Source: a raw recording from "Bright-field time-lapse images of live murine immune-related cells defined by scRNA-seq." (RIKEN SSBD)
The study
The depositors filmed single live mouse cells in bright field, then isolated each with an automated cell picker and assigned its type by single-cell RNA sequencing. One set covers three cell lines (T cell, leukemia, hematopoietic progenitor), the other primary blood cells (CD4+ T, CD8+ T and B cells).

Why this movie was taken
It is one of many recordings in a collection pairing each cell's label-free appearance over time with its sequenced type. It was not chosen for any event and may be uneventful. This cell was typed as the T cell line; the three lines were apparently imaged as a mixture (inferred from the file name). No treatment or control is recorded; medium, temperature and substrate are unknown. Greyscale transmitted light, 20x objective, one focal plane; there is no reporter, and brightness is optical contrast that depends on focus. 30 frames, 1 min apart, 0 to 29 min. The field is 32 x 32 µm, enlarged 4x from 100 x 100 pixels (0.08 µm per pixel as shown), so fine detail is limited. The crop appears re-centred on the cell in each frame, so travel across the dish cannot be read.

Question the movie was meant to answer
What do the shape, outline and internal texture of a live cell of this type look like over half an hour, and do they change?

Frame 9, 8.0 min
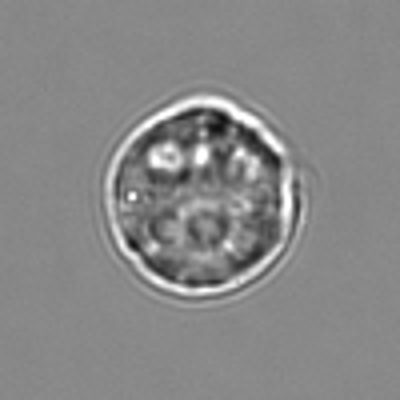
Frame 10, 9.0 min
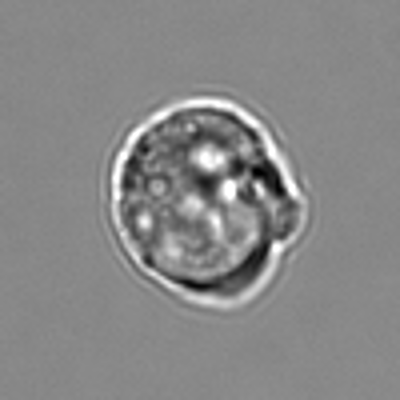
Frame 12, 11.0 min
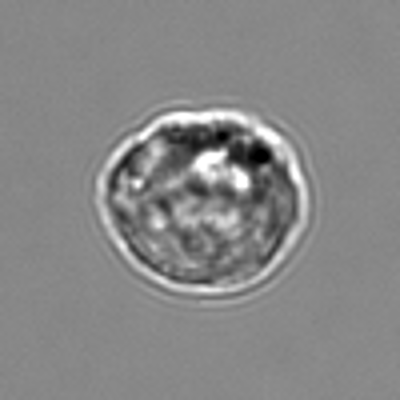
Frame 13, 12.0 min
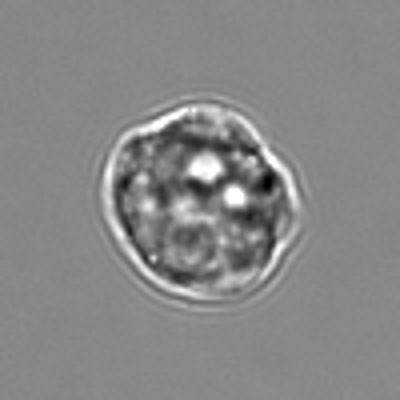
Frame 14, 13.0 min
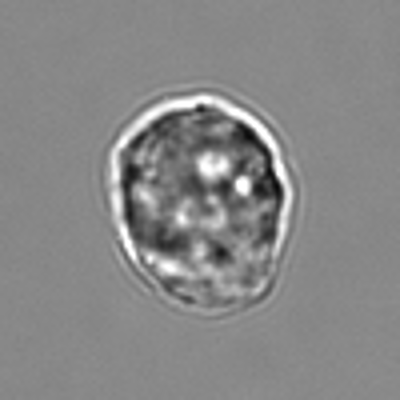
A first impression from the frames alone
One surface patch seems to protrude repeatedly, always on the same side of the large refractile body. Seen: by-eye angles from the contact sheets (about ±15-20°) put most clear protrusions about 105-180° clockwise from the large refractile body. These are at 9, 13, 14-15, 20-21, 24-27, 28 and 29 min. They almost never appear at the matching anticlockwise angle. The summary gave only the unsigned angle, so the constant side is the new part. When the body swings back between 26 and 27 min, the protrusion swings the same way. Exceptions are the 12 min dome on the body's own side and the 16 min lobe at about 75-80°. Known: moving leukocytes usually protrude ahead of the nucleus and keep the centrosome and many organelles behind it. Inferred: this rounded cell may hold a weak, lasting front patch although no polarised shape lasts. The events are not independent, because neighbouring frames share protrusions, so chance is not excluded.

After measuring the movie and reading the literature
Bulges cluster opposite a T-line cell's bright granule
In one filmed T-line cell, all 11 frames with a large bulge between 13 and 28 minutes had it on the side roughly opposite a bright granule, but the granule hardly moved during that time, so the film cannot tell whether that side belongs to the cell or to a fixed direction in the dish.

Moving lymphocytes usually have a protruding front and a rear that holds vesicles. The first reader suggested that a rounded T-line cell keeps a trace of this: from 8 to 29 min its bulges seemed to come from one side, 105-180 degrees clockwise of a bright body.

Three tests the biological reading needs did not support it. Shuffling body angles among onsets gives p=0.27. Step by step, body and bulge do not move together (r=0.13). Same-line cells disagree: plate7_90 has bumps beside its dark body in 3 of 5 measurable frames, and plate12_42 shows no relation. Other tests cannot be run, since nothing marks the surface, nucleus, centrosome or actin.

The side bias itself is real. Large protrusions occur in 11 of 22 frames, and in all 11 the largest lies 105-179 degrees clockwise of the body, mean 133. They form about six bursts. With small pieces included it is 28 of 36. The 12 min dome is a true exception. The body hardly moves in this period, so a fixed image direction fits equally well (R 0.925 against 0.927). The joint swing at 26-27 min is real, but the next step is opposed.

Frames 1-8, which the reader left out, offer the only large change of direction. The bulges there point to the top of the image, almost opposite to later, and the granule-rich side lies lower. With my hand-chosen body the mean offset is again 132 degrees. I do not rest on that number: several bright objects are present, randomly chosen candidates give R 0.74 against my 0.90, and automatic back-tracking gives an early R of only 0.32. A texture landmark needing no object identity gives R 0.79, rank 3 of 30 time shifts. That is suggestive, from one reorientation.

plate7_82 repeats the coarse arrangement: 18 of 20 frames have the bulge 154-236 degrees from a dark body, though a touching neighbour and a steady orientation confound it. So bulges lie roughly opposite the landmark in 2 of 4 T-line cells, counting this one. A consistent clockwise side is not supported. The leukemia cell of plate14_70 is overtly polarised by eye but gave no valid angle.

I give a weak intrinsic axis about 45%, chance about 30%, a dish-fixed cue about 25%. A single focal plane could also make different patches look like one; re-centring could not create the bias.

The record reports nothing on this and no source paper was found. The nearest result opened is sequential blebbing from one membrane region in drug-treated T cells (PMC2808253); rear vesicles in polarised T cells are also known (PMC13503823). What is left as new is small: one unstimulated, rounded cell.

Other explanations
1. Fixed direction in the dish (flow, gradient, tilt): about 25%. For: lab and body frames fit equally at 9-30 min, and also in plate7_82. Against: large protrusions at 0-7 min point elsewhere (mean 343 against 158 deg), a fact independent of body identity, so the cue would have had to change.
2. Chance or serial dependence: about 30%. About 10 bursts in two main directions; shift ranks 2-5 of 30 and 4 of 22; inconsistent cells.
3. Geometry, not polarity: bulges are clear of granules, so bright texture lies elsewhere by exclusion; a displaced nucleus could do the same. The landmark was sought only within 0.72-0.78R, which reduces but does not remove this. It overlaps the best explanation and cannot be separated without nuclear and actin markers.
4. Misidentified early body: quite possible. Jumps of 56 and 52 deg occur at frames 8-9 and 9-10, and automatic back-tracking disagrees with me. This removes the precise 172/175 deg agreement, not the frames 9-30 result.
5. Projection: one focal plane; bulges toward or away from the objective are missed, and tilt could bring different patches to the same apparent place. Not excluded. Re-centring shifts the crop without rotating it, and consecutive frames all differ (8.6-12.5 grey levels), so re-centring or repeated frames are rejected as causes.

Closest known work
Nearest: PMC2808253 (opened, passages): nocodazole-treated CCRF-CEM T cells extend sequential blebs in one region of the membrane and move progressively one way; uropod proteins still cluster. Same: repeated blebs from one region of a T line. Differs: drug, chemokine, ICAM-1 and markers; most resting cells unpolarised; no organelle angle in the passages read.
PMC13503823 (opened, passages): endo-lysosomes gather at the uropod of chemokine-polarised murine CD8 T cells. Same: vesicles opposite the front. Differs: confined, migrating, stimulated.
PMC9337749 (opened, passages): review of how blebs are biased to the front, including without external cues.
PMC3212573 (opened, passages): Dictyostelium detached into liquid keep a persistent pseudopod direction. Other organism, no organelle landmark.
PMC7028084 (opened, passages): Arp3 loss gives blebbing, rounder CTLs; no recurrent site in the passages read.
PMC9179490 (abstract only): centrosome behind the nucleus in migrating Dictyostelium.
Left as new: only the angular record in an unstimulated rounded T-line cell, one cell.

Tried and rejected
Clockwise handedness: rejected as general, plate7_82 gives about 199 deg. Co-rotation within 9-30 min: no support. Precise co-rotation of 172 and 175 deg: not kept as a result, because automatic back-tracking does not reproduce my early body. Shuffle p below 0.001 for the whole movie: set aside, neighbours are dependent. A check returned no output and was replaced by a check. Automatic darkest-peak tracking in plate7_90 jumps between objects; replaced by hand positions. Watershed pieces at the contact in plate7_82 (215-236 deg) dropped as artefacts. Search for lymphocyte swimming found nothing relevant.

